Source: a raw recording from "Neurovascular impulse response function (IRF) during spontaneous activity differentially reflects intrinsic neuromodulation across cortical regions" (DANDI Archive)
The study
The authors use widefield imaging of dorsal cortex in awake, head-fixed mice to ask whether the coupling between spontaneous neuronal activity and haemodynamics depends on neuromodulation. Pupil, whisking and body movement track arousal.

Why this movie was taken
It is one of the control recordings with a mutant GRAB-NE sensor designed not to respond to norepinephrine, to show what the green channel does without norepinephrine sensing. Female C57BL/6 mouse B6_247, windows over both hemispheres, anterior up (the picture may be rotated or mirrored), no stimulus. Left: mutant GRAB-NE fluorescence, corrected for haemoglobin absorption; vessel artefacts can remain. Right: total haemoglobin (blood volume); dilating vessels brighten. Each pixel is shown as change from its clip median, so static anatomy is removed; black to white is -3.0 to +3.8% dF/F (left) and -3.9 to +3.9 uM (right). Calcium is not shown. The clip is 54 s of a 10 Hz, 6000-frame recording: 181 frames, 0.3 s apart, every second one interpolated. Smoothed; single cells not resolved; motion and bleaching not corrected for the clip; spatial scale not recorded. Pupil is 35-43% of eye diameter until about 48 s, then widens to 58%; body movement is highest at 48-54 s. The clip was not chosen for its content and may be uneventful.

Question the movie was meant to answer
Do mutant-sensor fluorescence and blood volume change over time, where, and do any changes accompany pupil or movement changes?

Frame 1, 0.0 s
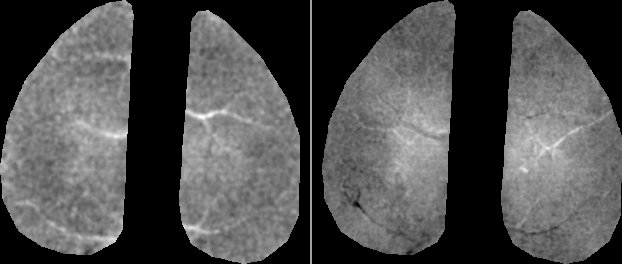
The cortex of this awake mouse is resupplied with blood continuously: pial arteries run over its surface and dive into the tissue, capillaries exchange oxygen, and veins drain largely toward the midline sinus. Arterial smooth muscle sets the inflow, relaxing or constricting in response to local neurons, astrocytes and neuromodulators. One of these is norepinephrine, released by locus coeruleus axons across the cortex as arousal rises; in other work it both excites cortical circuits and constricts vessels. The mutant GRAB-NE here should not respond to it, so any fluorescence change must come from something else, such as imperfect haemoglobin correction, autofluorescence or motion.

At the start, with the pupil moderately small, blood volume is already uneven. It is above its clip median in medial, mid-to-posterior cortex of both hemispheres and below it in the anterior cortex, and this rough symmetry suggests a shared bilateral drive. A branching vessel in one hemisphere, probably a pial artery, stands out as blood-filled and likely dilated, while several other vessels read low. Mutant-sensor fluorescence stays near its median across most of the tissue. Its clearest increases follow large vessels, several reaching the midline and probably veins, so they are best read as residual absorption error, not norepinephrine.

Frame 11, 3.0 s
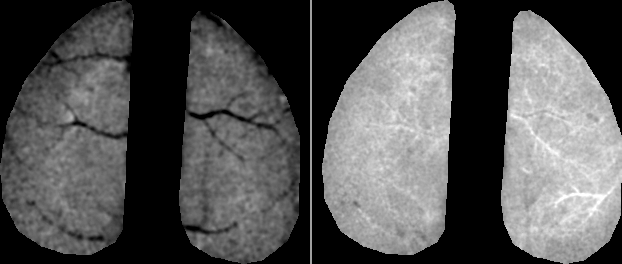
The cortex moves from a local, medial blood-volume increase to a rise across both hemispheres. The medial increase fades by about 1.5 s, along with the blood-filled pial branch within it, which fits a probable artery returning toward resting tone. Volume then climbs, mostly after 2.4 s, and a branching vessel entering from the lateral edge of posterior cortex fills strongly. This is probably a dilating pial artery, with the tissue it and its neighbours supply filling too. The bilateral spread suggests a shared drive, though the pupil stays within its small range.

Not all of this need be dilation. An oblique tributary of a midline-reaching vessel, probably a vein, switches from low to high volume in 0.6 s, faster than passive venous filling should allow, so slight brain movement may contribute.

Mutant-sensor fluorescence reverses to negative along the large vessels and dips modestly in tissue. Without norepinephrine sensitivity, this probably reflects residual haemoglobin absorption or motion.

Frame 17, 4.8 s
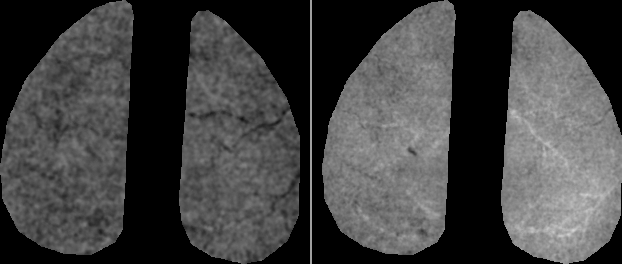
The cortex is letting the blood-volume surge go: tissue volume stays high in both hemispheres until about 3.6 s, then falls quickly, nearing its median by 4.8 s. The lateral posterior vessel fades first, while trees converging on the midline fill most strongly around 3.6-3.9 s and outlast the tissue signal. This order fits blood passing from probable arteries through capillaries into draining veins as arterial muscle regains tone, although flow direction is not visible. The earlier oblique tributary stays filled for most of the interval, which weakens a momentary twitch as its cause, but not a lasting brain shift.

One short segment beside a midline tree drops in volume from 3.9 s and deepens, probably local constriction or slight displacement.

Mutant-sensor vessel deficits vanish by 3.9 s, while those vessels are still full, and partly return in one hemisphere at 4.8 s. Volume alone therefore does not explain them; oxygenation-dependent correction error or motion is likelier. Tissue fluorescence only fluctuates.

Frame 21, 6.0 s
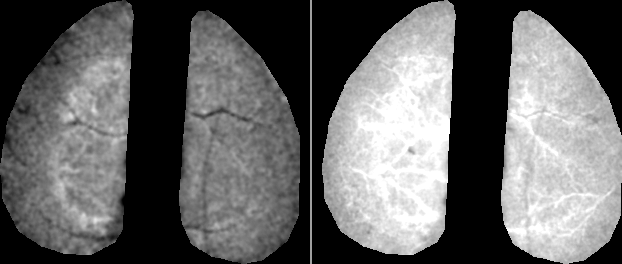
A second, much larger blood-volume surge begins, strongest in the medial cortex of one hemisphere. Tissue there is near its median at 5.4 s; by 6.0 s a branching network and the tissue around it have filled together, and much of the medial zone reaches the display ceiling, hiding its true peak. About four-fifths of the tissue in each hemisphere is then more than 2 uM above its median, though the other hemisphere peaks lower. Its lateral posterior tree, probably arterial, had already refilled by 5.4 s. Fast arterial dilation driven by local activity is plausible, but so steep a rise leaves room for a motion contribution. At 5.4 s, vessels in both hemispheres show faint paired positive and negative edges, which suggests slight brain displacement just beforehand. The pupil remains within its small range.

The mutant sensor's tissue signal now rises too, in an arc along the lateral border of the surge, while lateral cortex stays lower. This is unlikely to be norepinephrine; haemoglobin overcorrection or activity-linked autofluorescence is likelier. Midline-reaching vessels stay negative. The short low-volume segment weakens as surrounding tissue fills.

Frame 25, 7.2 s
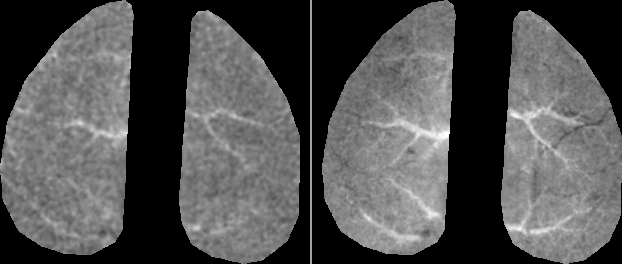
The cortex lets its second blood-volume surge drain away, and most of the fall takes only about 0.6 s. The fine medial network and its tissue stay near ceiling through 6.6 s and are close to median by 7.2 s, with lateral cortex falling below it. In the other hemisphere, the lateral end of the posterior tree empties and another lateral vessel turns low, probably an artery regaining tone. Trees converging on the midline stay full and stand out most at 7.2 s, which strengthens their reading as veins receiving the outflow. This handover between vessel types is hard to explain by motion alone.

The mutant sensor's medial arc fades by 7.2 s, lateral tissue recovers to median, and the probable veins flip from negative at 6.0 s to weakly positive at 6.6 s and clearly positive at 7.2 s while still blood-filled. A changing oxygenation of venous blood, imperfectly corrected, could produce this, and norepinephrine is unlikely to. The pupil stays in its small range, so no arousal shift accompanies the cycle.

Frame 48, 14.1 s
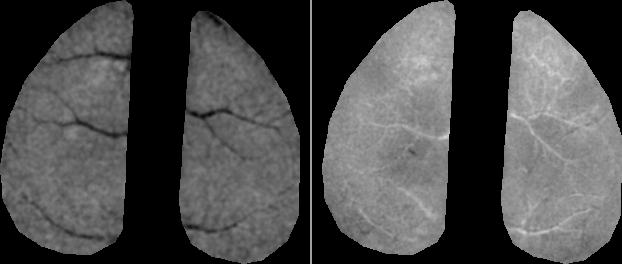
The cortex goes through a third blood-volume surge and starts a fourth, so volume is rising and falling in repeated waves with shifting geography. Tissue in both hemispheres is filled by 8.4 s, and midline-converging probable veins stand out by 10.8 s. They stay full at 12.0 s after tissue has fallen, with an anterior-medial patch below its median, again fitting inflow followed by drainage. By 13.2 s fine, winding anterior vessels fill in one hemisphere, joined by anterior tissue in both; they are probably dilating arteries. The refilling is not smooth: at 13.8 s most tissue drops back to or slightly below its median while anterior cortex stays highest. Medial mid-cortex, which led the second surge, now lags, suggesting locally varying arterial drive. The pupil remains in its small range, so no marked arousal shift is needed.

The mutant sensor's probable veins are negative at 8.4 s, vanish by about 11.4-12.0 s and deepen again by 13.2-13.8 s, roughly following the filling phase. This strengthens the case for imperfect correction as blood oxygenation changes. Its tissue signal dips broadly at 8.4 and 10.8 s but recovers between them while volume stays high, so volume alone cannot explain it; motion or correction error could.

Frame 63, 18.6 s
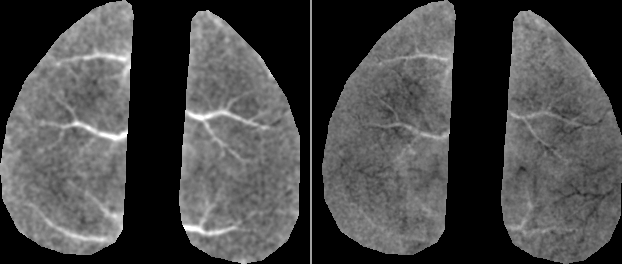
The cortex completes the fourth blood-volume surge and then overshoots, falling below its median. The surge has two phases: both hemispheres are filled by 15.0 s and ease at 15.6 s, then refill at 16.2-17.1 s with the focus moved from anterior to mid-cortex, so local drive probably shifts within one wave. From 18.0 s, fine branching trees turn low. By 18.6 s the lateral posterior tree that filled in earlier surges is sharply depleted, along with anterior and lateral tissue, while midline-converging vessels stay full. This contrast strengthens the artery and vein readings and fits arterial constriction, although the pupil stays small.

The mutant sensor's probable veins go from negative to faint or mixed, then strongly positive by 18.6 s, again late in drainage, as expected if oxygenation is imperfectly corrected. Its tissue signal also jumps from 18.0 to 18.6 s as volume falls, yet an anterior-medial patch is low in both signals, so no single volume error explains it. Constriction here therefore cannot be credited to norepinephrine from this channel.

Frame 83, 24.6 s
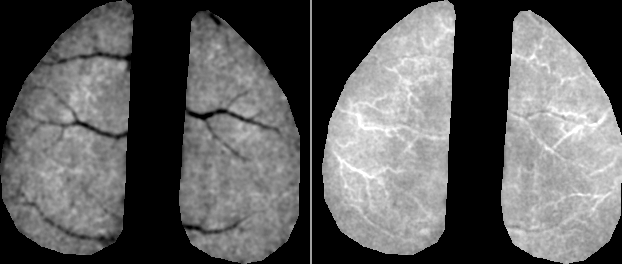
The cortex turns a sharp probable arterial constriction into its clearest arterial dilation so far, in both hemispheres. After the overshoot, tissue volume recovers by 19.2 s but does not settle: it dips again at 20.4 s, and at 21.0 s one hemisphere refills while the other stays near median. Midline-converging veins remain full. By 23.4 s fine branching trees in both hemispheres read low, and by 24.0 s tissue is about 1.4 uM below its median. At 24.6 s many of the branches have filled strongly and tissue is 1.7-1.9 uM above median. Several enter from the lateral edge and branch inward, as middle cerebral artery branches do in mice, which strengthens the arterial reading. Their in-place reversal suggests changing calibre, perhaps as smooth muscle relaxes under shared bilateral drive. So large a swing in 0.6 s is fast, and paired vessel edges at 24.0 s suggest that slight displacement adds to it. The pupil remains small.

The mutant sensor's veins are negative by 19.2 s, weaker at 21.6 s as tissue dips, near zero at 23.4 s and deeply negative at both 24.0 and 24.6 s, across the volume trough and the peak. Oxygenation-dependent correction error or motion still fits better than norepinephrine.

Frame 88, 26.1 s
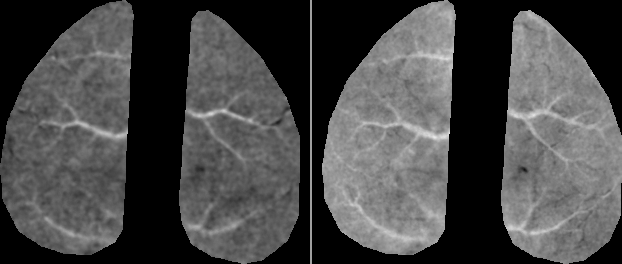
The cortex hands its clearest arterial dilation on from probable arteries to veins within about 0.6 s. The lateral-entry branches that were full at 24.6 s are already fading by 25.2 s, as the trees converging on the midline fill in both hemispheres. Tissue volume peaks at 25.2 s, still lower than in the 6 s surge, and halves by 25.8 s, while the probable veins remain full at 26.1 s and fine anterior vessels in one hemisphere turn slightly low, which suggests their muscle is regaining tone. Venous filling this fast fits drainage only loosely, since in other work venous volume changes more slowly, so mis-estimated oxygenation may contribute. A small focal deficit in posterior medial cortex of one hemisphere persists from 25.2 s, perhaps a constricted or displaced vessel.

The mutant sensor's veins flip from deeply negative to positive between 24.6 and 25.8 s, this time as they fill rather than late in drainage. Its tissue signal falls, most in lateral cortex, leaving a relatively bright medial arc in one hemisphere much like the one at 6.0 s. With the pupil still small and no norepinephrine sensing, changing venous oxygenation plus imperfect correction remains likeliest.

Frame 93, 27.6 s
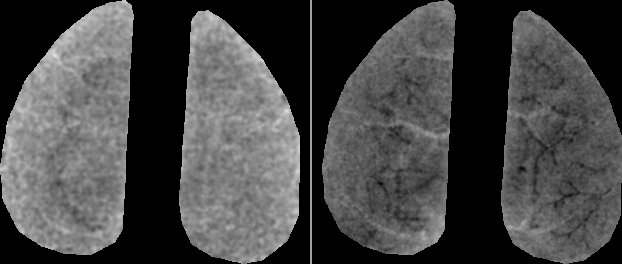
The cortex swings from this dilation into probable arterial constriction across both hemispheres, a wider and longer overshoot than the one at 18.6 s. Fine branching trees begin to read low at 26.4 s and deepen steadily to 27.6 s. In one hemisphere the deepest loss lies in medial mid-to-posterior networks; in the other it includes mid- and lateral cortex and the posterior tree that enters laterally and was full at 24.6 s. The midline-converging veins stay faintly full, as expected when inflow falls before outflow. The focal posterior-medial deficit, present since 25.2 s, is now joined by neighbouring low branches, so it was probably an early-constricting arterial segment rather than a displaced vessel.

The mutant sensor's veins lose their positive signal by 27.0 s, and its tissue signal then climbs across both hemispheres, strongest laterally, leaving a darker medial zone in one. In a working sensor, this rise during constriction could pass for norepinephrine release. Here, with the pupil still small, haemoglobin-correction error or activity-linked autofluorescence is likelier.

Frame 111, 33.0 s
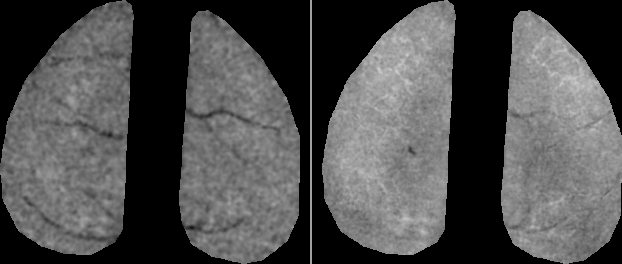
The cortex deepens its constriction to a low point at 28.2 s, then releases it unevenly and begins another dilation. At the trough, fine trees in both hemispheres are at their darkest and tissue is about 1.6 uM below its median. Most of them have faded by 28.8 s, but one hemisphere's posterior lateral branches stay low until about 31.2 s, so tone relaxes unevenly. Tissue volume hovers below median, dipping again at 30.6 and 32.4 s, before anterior and lateral tissue fills in both hemispheres at 33.0 s, with fine anterior branches standing out. Medial mid-cortex lags, and a tiny medial deficit persists in one hemisphere, perhaps a locally constricted segment. The pupil remains small.

The probable veins do not simply drain: their volume signal is low at 28.2-28.8 s, high at 29.4 s, low at 30.0 s, high at 30.6-31.2 s and low at 31.8-33.0 s. Reversals within 0.6 s are too quick for passive venous filling, which weakens the earlier drainage readings. The mutant sensor's veins often reverse in step, suggesting shared motion or oxygenation error. Its tissue signal peaks about 1% above median at the 28.2 s trough and sinks as volume recovers, fitting residual haemoglobin absorption rather than norepinephrine.

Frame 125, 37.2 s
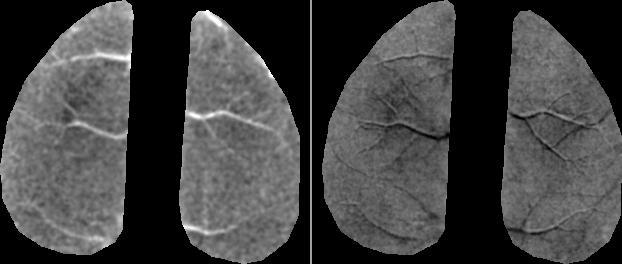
The cortex runs through a smaller constriction and refilling, then the brain probably shifts, so the last step is not purely vascular. Medial mid-cortical volume falls by 33.6 s, and at 34.8 s tissue in all regions of both hemispheres is about 0.8 uM below its median. The lateral-entry branches of one hemisphere stay low, as constricted arteries would. Volume recovers from anterior cortex at 36.0 s, and by 36.6 s much tissue in both hemispheres and the posterior lateral tree have filled, probably through arterial relaxation, with medial mid-cortex of one hemisphere still lagging.

By 37.2 s tissue volume has dropped again, and vessels of both types carry paired high and low edges, the signature of displacement and the strongest so far. The mutant sensor's probable veins, faintly negative at 36.6 s, turn strongly positive. Parts of the window rim brighten too; the rim has done so whenever tissue volume fell, but here by more than the drop predicts. A working sensor could have made this resemble norepinephrine release; here motion plus correction error is likelier. The pupil stays small, so a slight body movement is only a guess. Some earlier abrupt vein reversals may likewise have been displacement rather than drainage.

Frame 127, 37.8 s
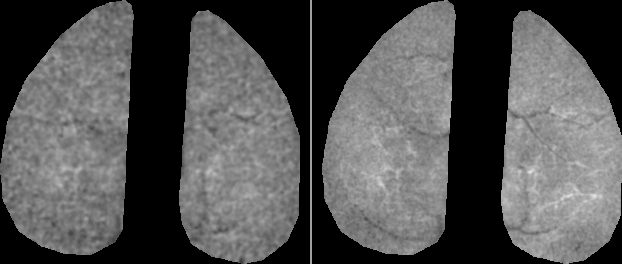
The cortex returns to the dilation seen just before the brain shift. By 37.8 s tissue volume is above its median in both hemispheres and the posterior lateral tree is filled again, as it was at 36.6 s. Fine branches in mid-to-posterior cortex of the other hemisphere have filled too, probably as arterial muscle relaxes under a shared drive. The paired vessel edges mostly fade in the same step, so the shift itself was brief. It need not explain the tissue drop at 37.2 s, because equally abrupt tissue swings occur without paired edges; a short constriction or a faster pulsation caught by sparse sampling remains possible. The probable veins read modestly low, and one keeps a partial paired edge, so the brain may not be fully back in place.

The mutant sensor's strong vessel and rim signals vanish within the same 0.6 s, leaving veins slightly negative and tissue modestly above median. For the veins, this loss together with the displacement edges strengthens the motion explanation; the rim signal also falls as volume recovers, as before. The pupil is still small, so the event does not mark a clear arousal shift.

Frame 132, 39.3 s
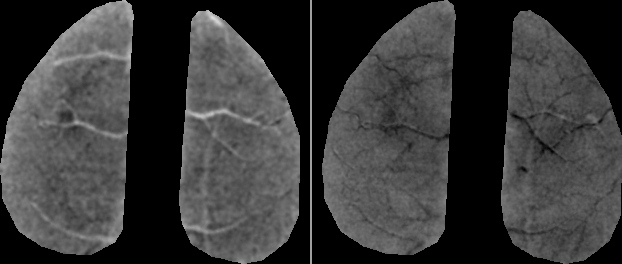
The cortex completes the dilation, then swings within 0.6 s into probable arterial constriction, strongest in anterior-to-mid cortex. Volume in the fine branching trees builds to 38.4 s, including the lateral-entry tree and medial branches, and by 39.0 s tissue is about 0.9 uM below median. The midline-converging veins stand out then, some with paired edges that suggest another slight shift, but many turn low by 39.3 s, with an oblique tributary darkening early. Such rapid venous reversal again argues against simple drainage. The posterior-medial deficit returns by 39.0 s, consistent with a segment that constricts early, although displacement remains possible.

The mutant sensor's tissue signal dips as dilation peaks and partly recovers, mainly laterally, as volume falls. Its veins turn strongly positive by 39.0 s and stay so even as many lose volume, while an anterior-medial patch is low in both signals. Oxygenation-dependent correction error probably contributes. The rim brightens again, about as much as it has in other volume falls, so it adds little separate evidence of motion. Because this vessel-and-rim pattern now lasts through a broad constriction, the 37.2 s burst may not have been displacement alone. The pupil remains small.

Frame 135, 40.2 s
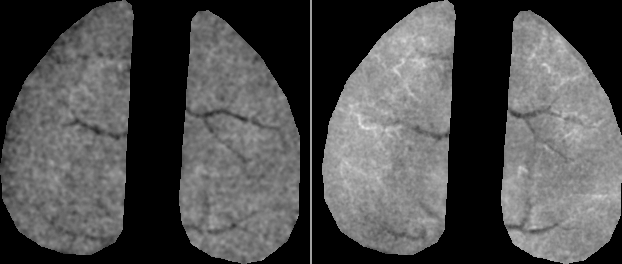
The cortex deepens its arterial constriction to 39.6 s, then reverses it within about 0.6 s. At the trough, fine branches and veins are both depleted in both hemispheres, and tissue is about 2 uM below its median, the lowest so far. By 40.2 s the lateral-entry tree and winding anterior branches are overfilled and tissue volume is high, most clearly anteriorly and laterally, while midline-converging veins stay low. Arteries filling before veins fits smooth-muscle relaxation raising inflow ahead of outflow. The posterior-medial deficit also turns blood-filled, supporting a vessel segment that shares arterial swings. Such a fast reversal still permits some motion or correction error.

The mutant sensor's veins go from positive to negative in the same step, although their volume stays low, so volume alone cannot set their sign; changing oxygenation or motion could. Rim signal falls as tissue refills, and lateral tissue fluorescence falls in one hemisphere, none of it attributable to norepinephrine. The pupil remains small.

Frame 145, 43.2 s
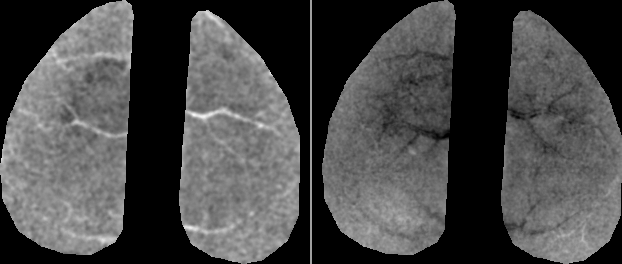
The cortex's vascular drive splits by region: the 40.2 s dilation collapses within about 0.6 s, a renewed rise fades first in anterior cortex, and anterior-to-mid medial cortex then empties. At 42.0 s volume is up in every region of both hemispheres, most posteriorly. The lateral posterior tree and an oblique lateral branch fill strongly in one hemisphere, while the other gains a diffuse posterior patch, probably through arterial relaxation driven by local activity. By 42.6 s anterior tissue is below its median while posterior tissue is still slightly above. At 43.2 s posterior cortex is near or modestly below median and stands out only against medial tissue farther forward, which depletes sharply with fine branches that join the midline vessels. A uniform arousal signal would not readily produce this contrast, and the pupil remains small.

The midline-converging vessels read mostly low, so clear venous filling after the 40.2 s arterial surge never appears, weakening that inflow-before-outflow reading. Paired edges from 41.4 to 42.6 s suggest slight displacement instead.

The mutant sensor's veins turn positive by 40.8 s and stay so. Its tissue brightens with volume at 42.0 s, most in a posterior patch; by 43.2 s lateral tissue brightens, but the anterior-medial zone is low in volume and only weakly bright. Correction error, motion or autofluorescence could contribute, but norepinephrine should not.

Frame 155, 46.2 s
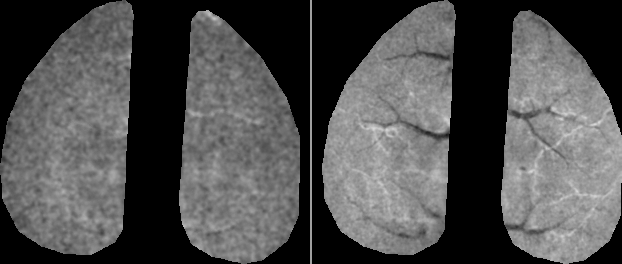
The cortex deepens, then relaxes, its depletion before its arteries dilate abruptly in both hemispheres, while midline-converging vessels stay low. The depletion spreads back from medial mid-cortex until, at 44.4 s, tissue in every region is about 1-2 uM below its median and the posterior filling is gone. It eases from 45.0 s, and at 46.2 s vessels entering laterally fill and branch inward as tissue volume rises. One filled branch crosses the depleted oblique tributary, clearly separating artery from vein. Such opposite responses at one site fit arterial smooth-muscle relaxation with little venous response better than simple displacement, although a slight shift may add to them. The midline veins themselves have been losing volume signal gradually through the interval, across both the trough and the dilation. The fine branches depleted at the trough mostly join them, so venules are likely involved. A small medial deficit also persists beside the filled arteries.

The mutant sensor's veins fade by 46.2 s. Its tissue signal dips at the 44.4 s trough and is near median as arteries fill. A lateral artery briefly reads negative at 45.6 s, just before filling clearly. Imperfect absorption correction during rapid oxygenation and volume change is likeliest, not norepinephrine; the pupil remains within its small range.

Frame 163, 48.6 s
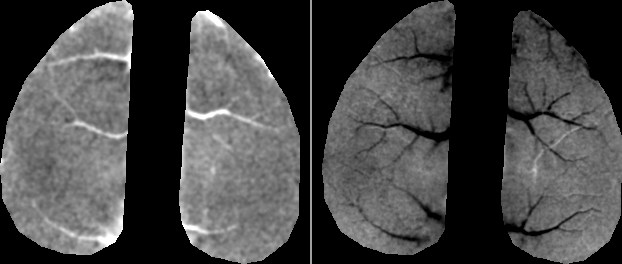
The cortex loses most of its arterial dilation as the mouse moves toward arousal, but one arterial branch stays dilated. Tissue volume falls at 46.8 s, rebounds at 47.4-48.0 s, then drops in both hemispheres, most clearly anteriorly, by 48.6 s. The branch crossing the oblique tributary stays filled through 48.0 s and then fades only partly, so tone varies locally.

The midline-converging veins and their tributaries darken steadily to the display floor, and ragged vessels along the anterior window margins, possibly dural, darken with them. Real emptying is possible: in other awake mice, large veins draining to the sagittal sinus and meningeal vessels lose total haemoglobin at the onset of locomotion (PMC11931294). Here the darkening begins before movement peaks. Imperfect separation of haemoglobin forms, as oxygenated blood flushes the veins, could exaggerate it.

The mutant sensor's veins and window rim turn positive from 46.8 s and intensify. This is not clearly ahead of arousal, because the pupil has been climbing from about 36% at 40-42 s to 43% at 46-48 s. The filled artery also turns faintly positive, so opposite volume changes give the same sign. A working sensor could have made this resemble arousal-linked norepinephrine release; here correction error plus motion is likelier.

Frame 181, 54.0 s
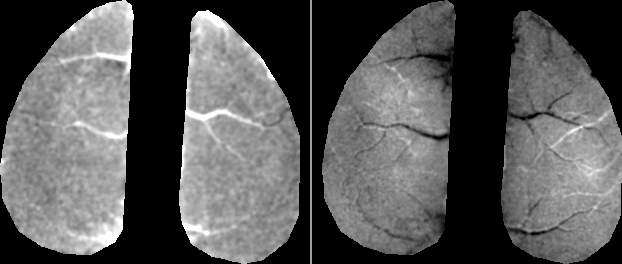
The cortex answers the mouse's movement and widening pupil with local, repeated arterial dilation and a brain-wide rise in mutant-sensor fluorescence. In one hemisphere's anterior-to-mid cortex, a fine branching network and its tissue fill by 49.8 s, fade by 52.2 s, refill along the same branches at 53.4 s and partly fade by 54.0 s. In the other hemisphere the persistent branch and its neighbours also brighten at 49.8 s, then dim; lateral vessels and posterior-lateral tissue fill at 53.4-54.0 s. This reuse fits arteries changing calibre, perhaps driven by sensorimotor activity. Between the pulses, at 52.2-52.8 s, tissue volume falls widely, about 1-1.4 uM below median.

The midline veins stay near the display floor through both pulses, easing by 54.0 s. That suggests a sustained loss of venous blood, a lasting oxygenation error or a position shift, not repeated emptying.

The mutant sensor's veins and rim stay positive. Its tissue signal is up in every region of both hemispheres from 49.2 s, peaks about 1.6% above median at 51.0 s and stays raised to the end, the largest and longest tissue rise of the clip. It persists while volume pulses come and go, so local volume alone does not set it. Fluorescence insensitive to norepinephrine thus follows arousal; correction error, motion or activity-linked autofluorescence could cause it. In other work, inert GFP in mouse visual cortex also rises about 1% at locomotion onset (PMC12119086).

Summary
Pial arteries feed the cortex and veins drain toward the midline. Arterial smooth muscle sets inflow, under local neural, astrocytic and neuromodulatory influence. Blood volume never settled. It surged at about 3 s, most strongly at 6 s in both hemispheres, and at 8-11 s and 13-17 s; the clearest filling of arterial branches came at 24.6 s. Branches that read as arteries filled and later depleted in place, with troughs at 18.6, 24.0, 28.2 and 39.6 s, fitting repeated dilation and constriction. Dilations returned at 33-38, 40.2, 42.0 and 46.2 s, and anterior and posterior cortex diverged at 42.6-43.2 s. As movement and pupil size rose, midline veins and anterior margin vessels fell to the display floor, and one hemisphere's anterior-to-mid network filled twice (49.8 and 53.4 s), with arterial branches filling in the other.

Early surges suggested artery-to-vein drainage. Later venous reversals were too fast, and veins read low beside full arteries, so that account is weak. The non-responding sensor showed brief tissue fluctuations and repeated vein-sign reversals throughout, then a sustained, brain-wide tissue rise from 49.2 s. Displacement was clearest at 37.2 s and likely at other moments, but its strength did not follow tissue volume.

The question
Both signals clearly change. Blood volume changes in tissue of both hemispheres and along vessels, for example filled at 6.0 and 25.2 s and depleted at 28.2 and 39.6 s. Most of these swings occurred while the pupil stayed at 35-43%, and tissue volume did not follow pupil or movement, so they do not require marked arousal. Mutant-sensor fluorescence changes along probable veins (negative at 24.6 s, positive at 18.6 s and from 46.8 s on) and in tissue. Its tissue signal does accompany arousal: as the pupil widened to 58% and movement peaked, it rose about 1-1.6% in every region (correlation with pupil 0.84 over 2 s bins, but only 0.4 before 46 s). One episode cannot establish coupling here, but tissue fluorescence also rose with the pupil in two other recordings with the mutant sensor, one from this mouse (0.85 and 0.86); it hardly did where the pupil stayed steady. Vein and rim fluorescence rose from 46.8 s, when the pupil had already been climbing for several seconds. None of this should be credited to norepinephrine.

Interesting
1. Blood volume swings bilaterally with a small pupil, every few seconds. This could be vasomotion entrained by spontaneous neural activity. I am fairly sure of the slower swings, less of those completed in one 0.6 s step, which could include aliased heartbeat or breathing. Test: relate the full 10 Hz recording to calcium and respiration, and image faster.

2. Arteries and veins take opposite signs, at 40.2 s and most strongly at 46-54 s. Veins may truly lose blood, making room for arterial dilation, as proposed for large draining veins at locomotion onset (PMC11931294); or oxygenated inflow may be misread as low volume. The contrast is clear; the cause is uncertain. Test: separate oxy- and deoxyhaemoglobin, and measure vessel diameter and oxygen tension directly.

3. A sensor blind to norepinephrine still brightens about 1% with arousal, enough to be mistaken for release. Volume alone is an unlikely cause: the tissue rise outlasts the volume pulses, and vein fluorescence is negative over full veins at 14.4 s and over low veins at 40.2 s, but positive over low veins at 54.0 s. Oxygenation-dependent error, motion or autofluorescence remain; green autofluorescence also reports neuronal activity in awake mice (PMC5759369). Test: repeat in sensor-free mice, with motion registration and brief oxygen challenges.

